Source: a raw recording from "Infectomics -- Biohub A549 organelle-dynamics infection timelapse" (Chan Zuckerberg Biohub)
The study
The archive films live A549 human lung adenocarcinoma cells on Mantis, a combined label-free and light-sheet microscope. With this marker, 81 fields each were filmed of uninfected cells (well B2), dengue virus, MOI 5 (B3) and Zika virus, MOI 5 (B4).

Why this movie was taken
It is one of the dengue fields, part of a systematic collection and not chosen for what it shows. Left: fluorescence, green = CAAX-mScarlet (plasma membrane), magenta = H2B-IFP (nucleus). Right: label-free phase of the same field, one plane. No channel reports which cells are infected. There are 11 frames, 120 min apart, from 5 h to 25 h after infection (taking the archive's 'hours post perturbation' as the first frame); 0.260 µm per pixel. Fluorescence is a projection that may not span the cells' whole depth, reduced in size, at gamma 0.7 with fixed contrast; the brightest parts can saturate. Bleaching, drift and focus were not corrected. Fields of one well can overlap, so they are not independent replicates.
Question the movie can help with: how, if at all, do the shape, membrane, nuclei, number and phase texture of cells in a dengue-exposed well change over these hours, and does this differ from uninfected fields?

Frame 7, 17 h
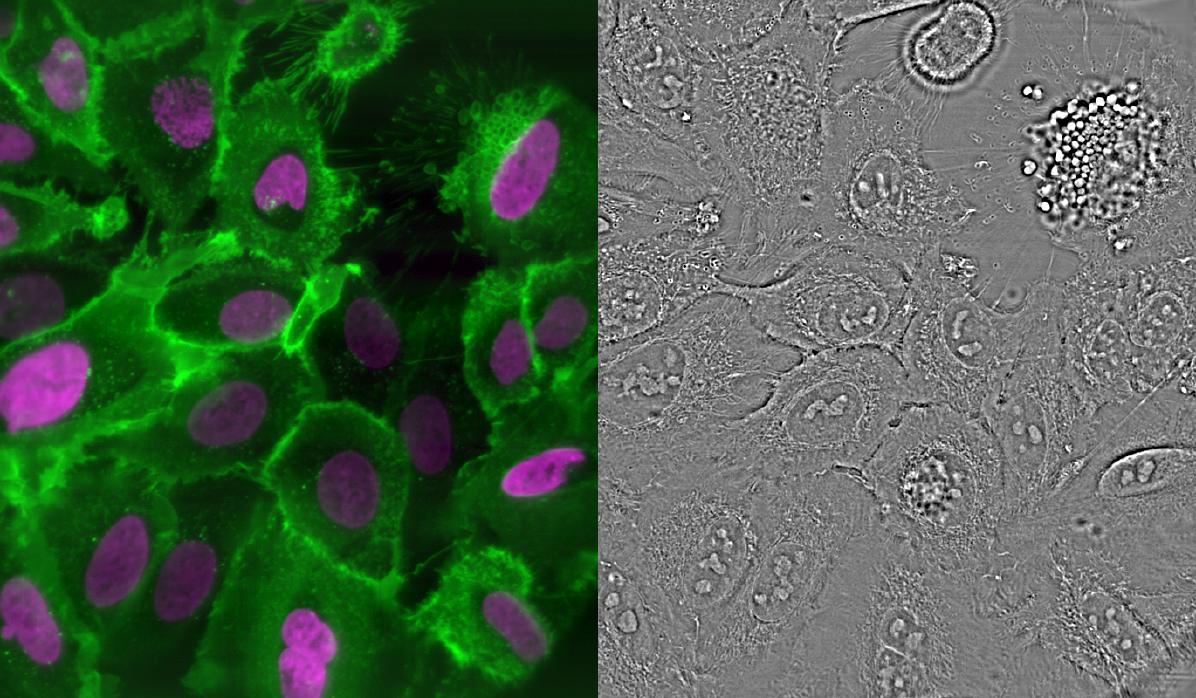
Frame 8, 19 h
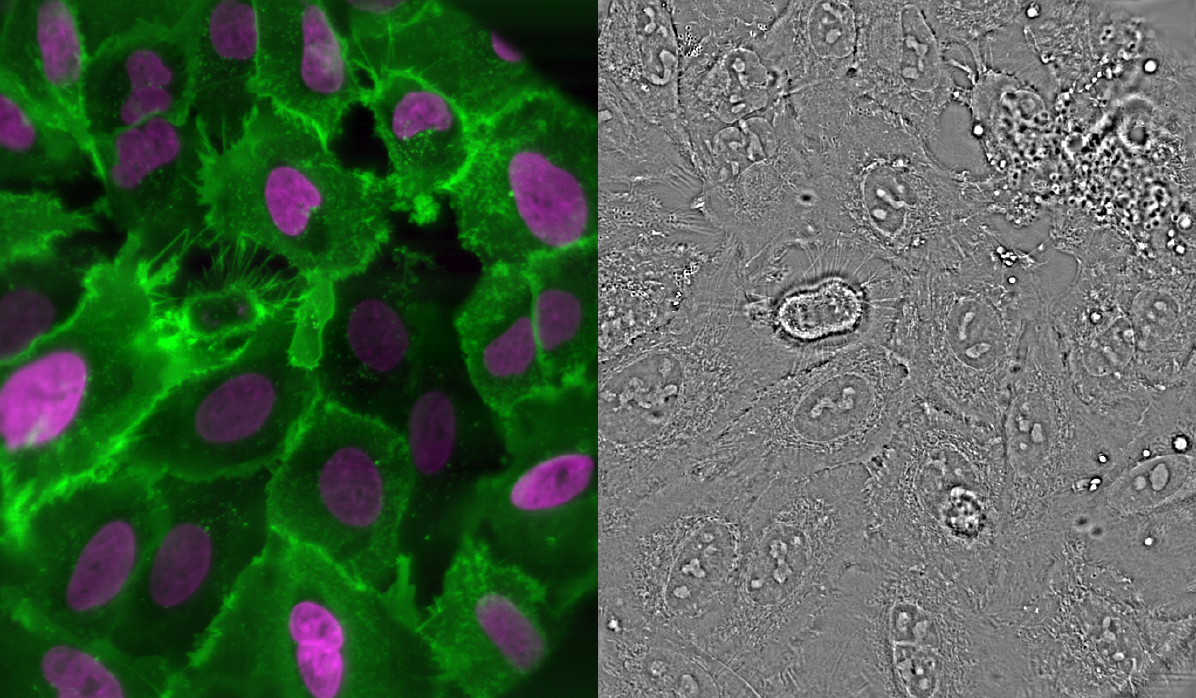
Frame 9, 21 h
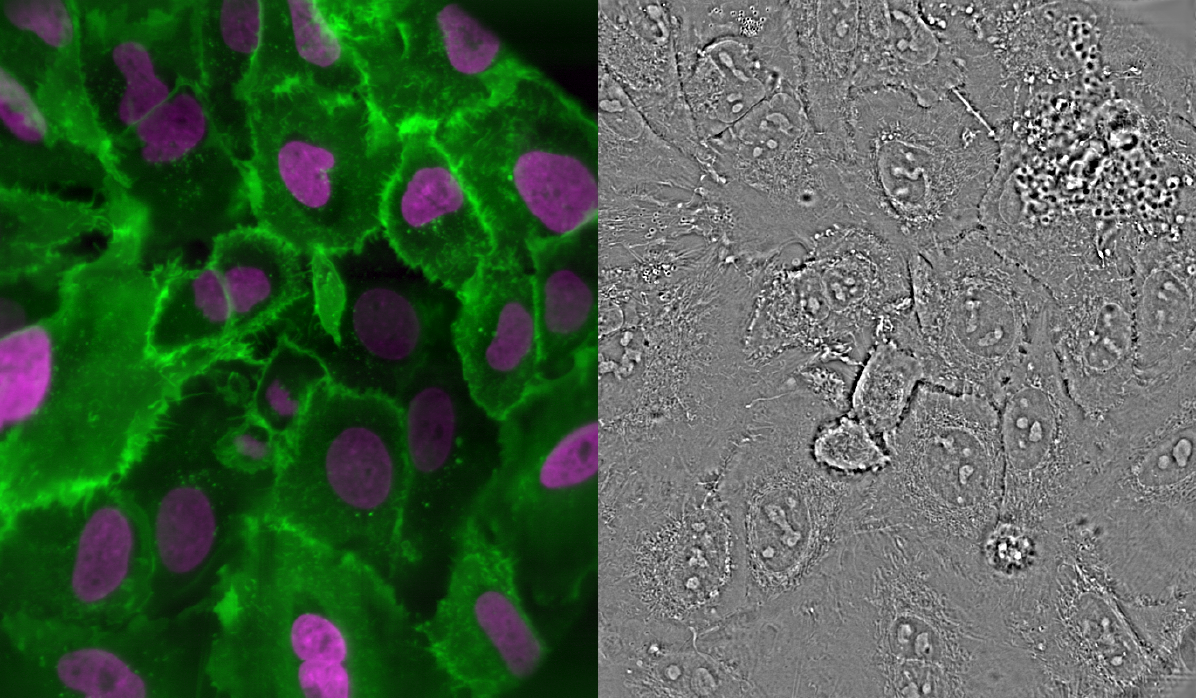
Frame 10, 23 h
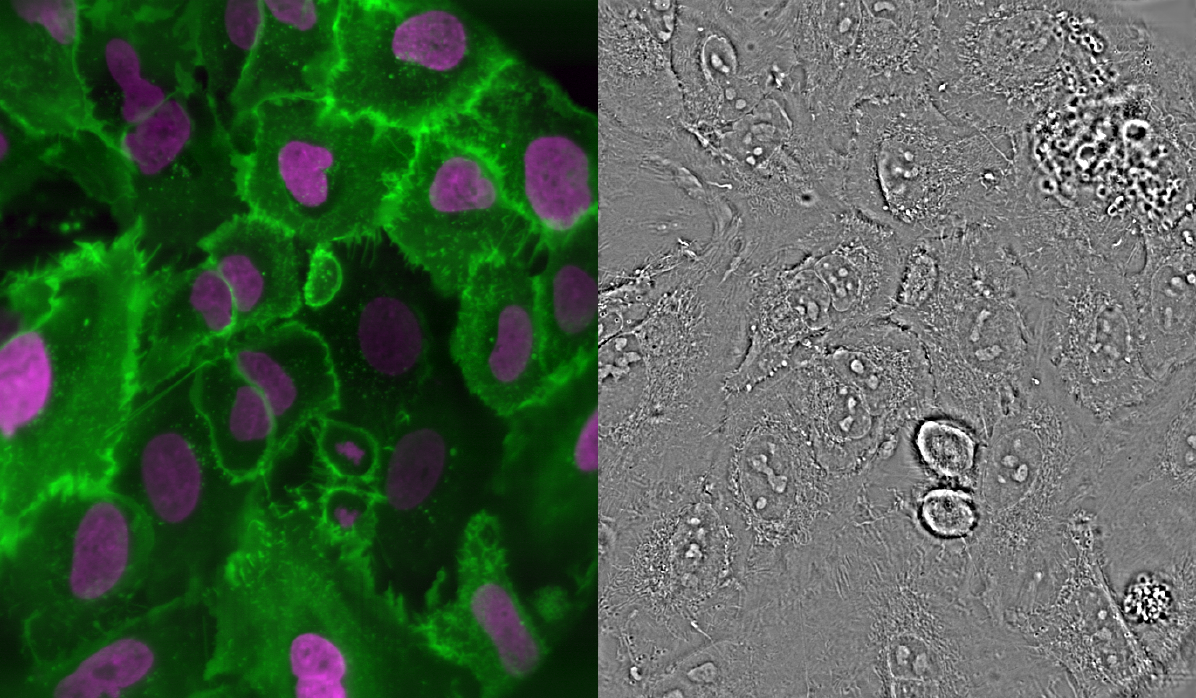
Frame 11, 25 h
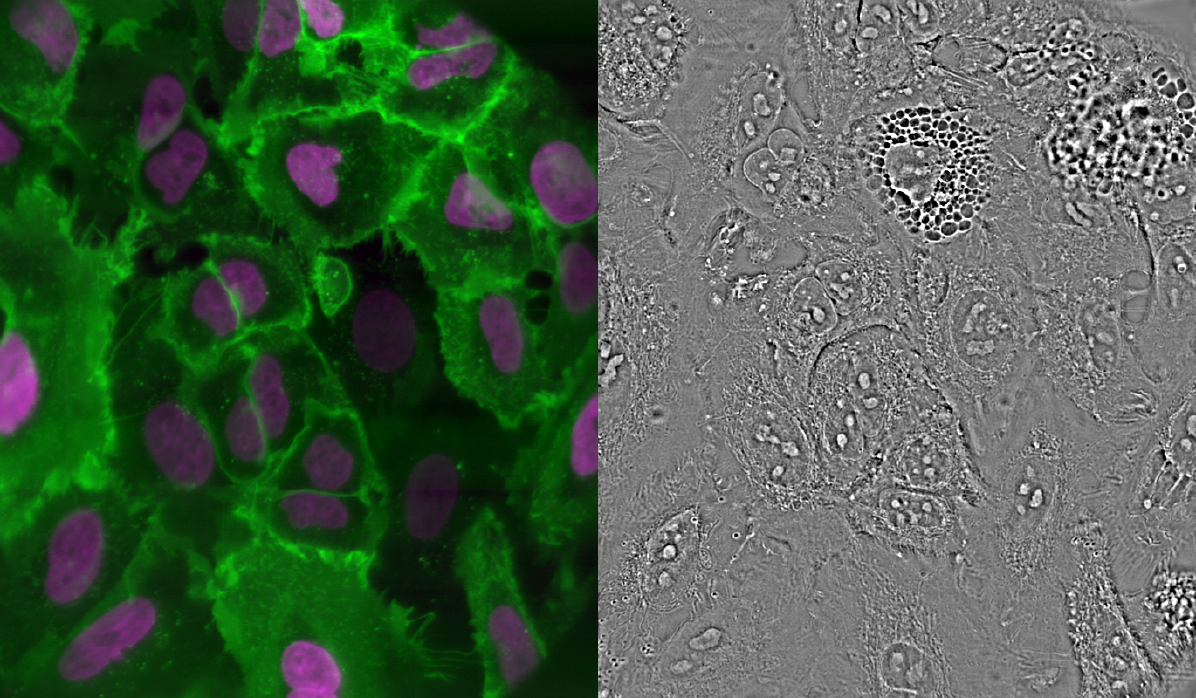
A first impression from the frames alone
Abrupt filling of a well-spread cell with vacuoles between 23 and 25 h. Seen: cytoplasm that was ordinarily granular at 23 h is packed at 25 h with round compartments ringing the nucleus. The cell stays spread with an intact outline and nucleus. Most neighbours keep normal texture, so a gross well-wide stress would have to act selectively. The earlier comparison found similar cells in a second dengue field at the same hour, and none in three uninfected fields or one Zika field. Established: flaviviruses remodel ER, and paraptosis-like ER vacuolation is described for Zika. Inference: this may be a late, switch-like dengue response in a minority of cells. A shared stress or endolysosomal swelling (osmotic, pH or PIKfyve-type) remains a strong rival.

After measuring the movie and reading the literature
A few dengue-well cells suddenly fill with vacuoles
At 23–25 h, seven spread cells in three dengue-exposed fields were filled with bubble-like compartments, some within one two-hour step, while none was seen in two uninfected fields or one Zika field; whether dengue causes this, and whether it can reverse, is not established.

What could not be tested comes first. No channel marks infection, ER or endolysosomes; there is one well per condition, the uninfected well got neither virus nor vehicle, scoring was unblinded, and filming stops at 25 h. Cause and compartment are therefore inferred.

The observation itself is real. In the main field, a spread cell with a notched nucleus is granular through 23 h and packed around its nucleus with dark, bright-rimmed compartments at 25 h, with nucleus and outline intact. Phase SD goes from 20.2 to 38.7 and strongly dark area from 4.3% to 15.3%. A cell beside the debris is similar but was not counted.

It repeats: seven spread cells in 3 of 3 dengue fields, all at 23 or 25 h, against none in two uninfected fields and one Zika field. At 25 h this is 5 cells against about 48 segmented nuclei, 0 against about 44 uninfected and 0 against about 19 Zika; the Zika absence is uninformative. Peak detector density is 26, 17 and 10 per box in dengue fields and at most 5 elsewhere. Against this, whole-frame counts overlap more (Zika 15, dengue 20 and 21 at 25 h), the detector misses fine foam, a first detector failed, and general phase texture rises in uninfected fields too.

One cell in field 002000 is granular at 21 h, foamy at 23 h and granular at 25 h. Only two of the seven cells have a later frame; the other is undecided. Its nucleus was not found at 25 h by the search, and its texture only partly returned to the earlier level in a different box. Reversal is probable, not shown.

Could the display have produced this? The phase panel is one plane, not a projection. Nuclei and normal neighbours are resolved in the same frames, so the vacuoles are unlikely to be focal artefacts, but a change of height could mimic the reversal. The fluorescence projection may hide thin CAAX rims, and one cell in 006001 does show bright borders around dark holes.

Perinuclear position and flattened shapes slightly favour swollen ER; endolysosomal swelling is nearly as likely. Dengue-induced vacuoles, presumably from ER, are known (PMC5342458). Left as new are the live timing and one probable reversal. The deciding work is blind scoring of all 81 fields per well, then 5-10 min imaging with organelle reporters, antigen staining of the same cells, and vehicle and inactivated-virus wells.

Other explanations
1. Well, inoculum or shared stress (evaporation, tonicity, pH, imaging) acting on susceptible cells: about 35%. For: one well per condition; clustering at 23-25 h; uninfected cells got no virus or vehicle. Against: most neighbours normal; two uninfected fields clean.
2. Endolysosomal swelling, with or without infection: about 35% as compartment. For: rounded compartments; a review links transient vacuoles mainly to acidic organelles. Against, weakly: flattened perinuclear forms.
3. Plasma-membrane-derived dilations or macropinosomes: about 12%. For: known in A549 after tonicity shifts; in 006001 one cell has CAAX-dark holes with bright borders. Against: no clear CAAX rims on most compartments in the main cell.
4. Irreversible paraptosis-like vacuolation: open. The 5 cells at 25 h have no follow-up; only one probable reversal argues against it. Vacuolated nuclei look intact.
5. Debris uptake: about 3%; vacuolated cells in 002000 and 006001 lie away from granule clusters.
6. Focal plane or reconstruction: about 3% for the vacuoles themselves, since nuclei and neighbours are resolved in the same frames; higher for the apparent reversal, because only one plane is shown.
7. Chance sampling of few fields: the field contrast is 3 of 3 versus 0 of 2, so not excluded.

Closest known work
Nearest: PMC5342458 (opened at keyword passages): review stating dengue and West Nile viruses induce vacuoles presumably from ER components, mechanism unknown, citing dengue work in Vero and hepatoma cells. Same: dengue-associated vacuolation, possible ER origin. What is left as new: live single-cell timing in a dengue-exposed A549 well (onset within one 2 h interval at 23-25 h) and one probable reversal; the passages read do not report these for dengue.
PMC9655878 (opened at keyword passages): plasma-membrane-derived vacuole-like dilations in A549 after tonicity shifts. Differs: imposed osmotic change, minutes, no dengue.
PMC11581322 (not opened; listing): transient vacuolization by BK polyomavirus in renal cells from 3 h at very high dose. Differs: virus, cell, early timing.
PMC8121593 (not opened; listing): dengue exposure vacuolates monocytic phagocytes. Differs: blood cells.
PMC7508361 and PMC9555206 (not opened; listings): Zika-induced caspase-independent death in myoblasts and paraptosis-type vacuoles in neural progenitors. Differs: virus, cells.

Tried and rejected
A blob-density score marked granular cytoplasm, nuclei and dead cells in every condition and failed to separate them. The rimmed-compartment detector finds the main cell and the 23 h cell of 002000 but misses fine foam and counts dead cells. A search for the reversing cell's nucleus at 25 h found none, so its identity rests on position and a sliver at the edge. Left-edge cell of 002000: fate undecided. An earlier idea of asynchronous bouts in dengue cells was dropped, because onset is known at two time points only. Two dengue fields and one uninfected field were not opened (five-movie limit).

